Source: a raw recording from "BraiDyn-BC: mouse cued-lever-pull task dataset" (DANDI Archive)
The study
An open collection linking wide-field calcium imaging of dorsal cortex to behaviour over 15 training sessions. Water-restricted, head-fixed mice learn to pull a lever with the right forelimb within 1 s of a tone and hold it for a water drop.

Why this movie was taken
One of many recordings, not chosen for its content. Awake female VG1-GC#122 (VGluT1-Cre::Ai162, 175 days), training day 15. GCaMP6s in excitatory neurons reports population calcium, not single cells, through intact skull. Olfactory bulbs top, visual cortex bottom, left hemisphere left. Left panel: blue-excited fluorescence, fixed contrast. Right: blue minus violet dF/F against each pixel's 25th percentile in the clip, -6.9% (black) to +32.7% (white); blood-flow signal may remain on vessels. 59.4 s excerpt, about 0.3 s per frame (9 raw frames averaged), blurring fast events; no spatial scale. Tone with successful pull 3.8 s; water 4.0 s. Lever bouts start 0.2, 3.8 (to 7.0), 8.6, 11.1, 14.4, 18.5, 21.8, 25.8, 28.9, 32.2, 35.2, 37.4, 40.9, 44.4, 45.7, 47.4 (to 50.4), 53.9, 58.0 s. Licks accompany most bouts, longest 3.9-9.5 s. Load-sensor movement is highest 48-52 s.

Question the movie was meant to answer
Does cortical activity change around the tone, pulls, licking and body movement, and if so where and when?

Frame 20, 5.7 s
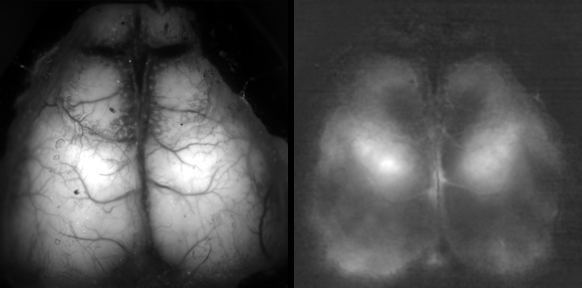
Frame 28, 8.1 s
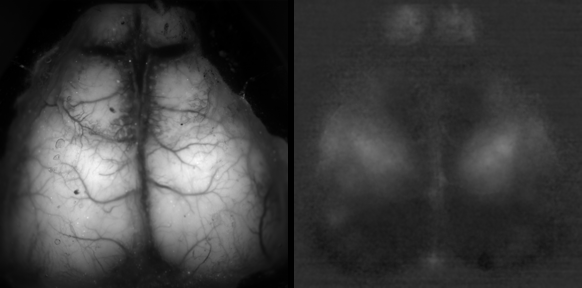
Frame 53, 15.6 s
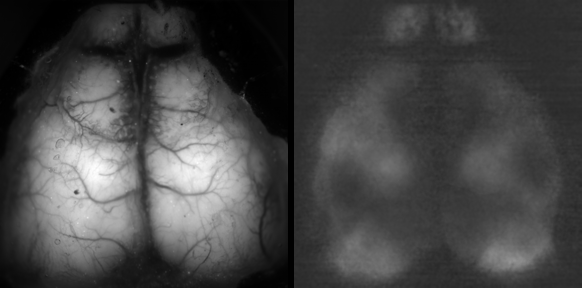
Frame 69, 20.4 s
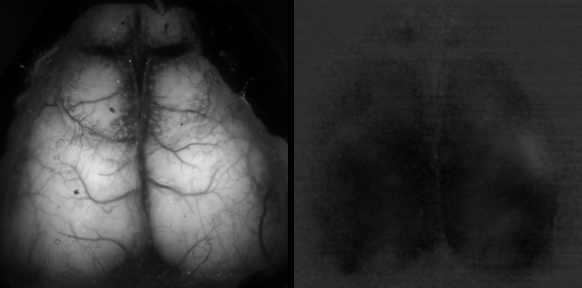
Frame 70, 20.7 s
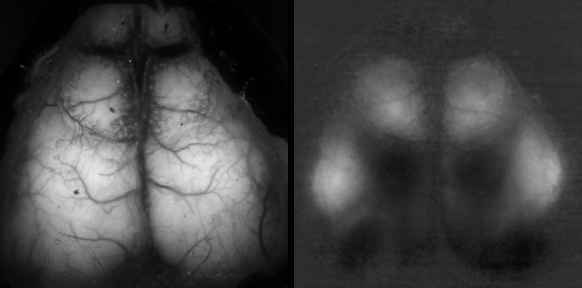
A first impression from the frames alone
A medial-posterior frontal module and the limb core act as a seesaw. Frames: roughly the same medial-posterior frontal spot is the dark hole inside the otherwise raised frontal crescent when limb cortex is active (4.8, 6.6, 26.7, 27.0, 45.6 s; also low at 30.3 s). It is raised when limb cortex is sunken (3.3, 57.6 s) and is a peak of the 20.7 and 37.5 s bursts. The limb core does the reverse. The notes treat midline states, bouts and bursts separately; this single opposed pair links them. Knowledge: medial frontal cortex contains whisker and premotor fields distinct from limb and orofacial fields. Inference: competition between a whisker or preparatory field and limb or tongue fields, through inhibition or shared thalamic control, could gate which movement is expressed. The exception is 35.1 s, when limb cortex rises moderately too.

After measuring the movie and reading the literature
Frontal spot and limb cortex: separate, not seesaw
A small frontal patch and the limb area of the mouse brain look opposed in some frames, but in all six movies checked they tend to rise together, with the frontal patch often peaking a little earlier, so they behave as two separate groups with different timing and not as a seesaw.

The claim needs the frontal spot and limb core to move in opposite directions through the recording. That test came out against it. The two are positively correlated in six of six movies from four mice, sit on the same side of their medians in 61-73% of frames, and remain positively correlated after slow indicator decay is removed. The causal tests, stimulation and silencing, could not be run.

The snapshots are real. At the named frames the spot is a bilateral hole in a bright frontal crescent, or stands up while limb cortex is sunken. But the hole is only darker than its neighbours: when limb cortex is most active, the spot averages 4.3% above baseline and is never below it.

The best evidence for opposition is a partial correlation of -0.74 once the cortical mean is removed. Sliding the frontal module in time, which destroys true opposition, leaves it as negative, and none of 18 such tests over six movies reached p below 0.15. Its sign also changes with the reference region. An injected strong seesaw is detected; a weak one escapes the partial test at two of three settings but is caught by the raw correlation, which in the real data shows nothing unusual.

What remains is separate membership and timing. The spot goes with barrel and other frontal cortex. Around bouts it peaks before limb cortex in 45 of 78, together in 26 and later in 7. Before a pull, frontal rises while limb falls in 36 of 78 bouts, more than the roughly 16% at arbitrary times, though not in one movie (2 of 13). So a brief pre-pull dissociation is probably real, but early frontal onset and decay of the previous limb response would produce it without any suppression.

Some results fit less neatly: two movies show no lead in their correlation, main shows almost none, and correlations turn negative in five of six when frontal is delayed by 0.6-1.5 s. Sequence and regularly repeated bouts can explain this; delayed suppression is not excluded.

Could processing make it? The per-pixel baseline and display can exaggerate a hole, 0.3 s averaging blurs onsets, and one-minute excerpts give few bouts. Blue-only signal agrees with the corrected signal, but violet alone was unavailable.

The nearest opened paper, the source itself, already describes secondary motor cortex recovering while limb areas stay raised. Timing shifts and global regression in mouse anticorrelation maps are discussed in PMC5648115. Competition or gating is inference, untested here.

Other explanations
1) Continuous mutual opposition hidden by a common drive: about 7%. For: partial r -0.74; snapshots; delayed negative lags. Against: raw r positive 6/6; shifted-module null 18/18; event residual r +0.27, and 0.00 after visual, orofacial and barrel signals. A common drive plus opposition cannot be fully separated from these data without perturbation.
2) Opposed change confined to the second before a pull. As a pattern, likely real (about 65%): 36 of 78 bouts against about 16% at arbitrary times. The window was chosen from main, so the fair count is the other five movies: 29 of 65. As active suppression, about 8%: limb decline may simply be decay from the previous bout while frontal activity starts early, which is part of the preferred account.
3) Display or processing: per-pixel 25th-percentile baseline and contrast create the visual impression of a dark hole, but not the positive correlations.
4) Vessel or blood-flow residue: unlikely. The hole is round and bilateral; blue-only r is +0.46 and blue-only matches the corrected traces (0.96, 0.95). Violet alone was not available.

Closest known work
Nearest: PMC12307678 (opened), same dataset; MOs recovers early while limb areas stay up. Differs: atlas-region averages, one session, no paired test. Left as new: only the bout counts and the check that mean removal makes the negative value; no new biology.
PMC5648115 (opened): mouse GCaMP6 seed maps after global signal regression; anterior-posterior anticorrelation under anaesthesia, reduced awake, linked to timing shifts. Different state and regions.
PMC8285666 (opened): whisker stimulus excites wM2 while orofacial cortex is briefly suppressed; stimulus-locked and orofacial, not limb.
PMC7179949 (opened): LocaNMF method for separating regional components.
PMC4923135 (abstract only): global regression may introduce spurious negative correlations; human fMRI.
PMC6608481 and PMC9808917 could not be opened.

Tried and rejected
Raw and rank correlation, with and without bursts; partial correlation with five regressors; lags; local contrast; low and high bands (both positive); event regression; decay removal; NMF with shifted-module null and graded injected seesaw; blue-only check. Corrected on checking: an earlier draft said frontal leads by 0.3 s in 4 of 6 movies (it is 3, plus one at 0.6 s) and called the half-of-bouts pre-pull result evidence against a dissociation, whereas it exceeds the arbitrary-time rate. Could not be run: optogenetic mapping or silencing, violet channel alone, full sessions, whisker video. Limits: regions in other mice placed by eye; shifts are not independent; raw-r shift null run in main only; NMF reconstructions keep 90-94% of variance.

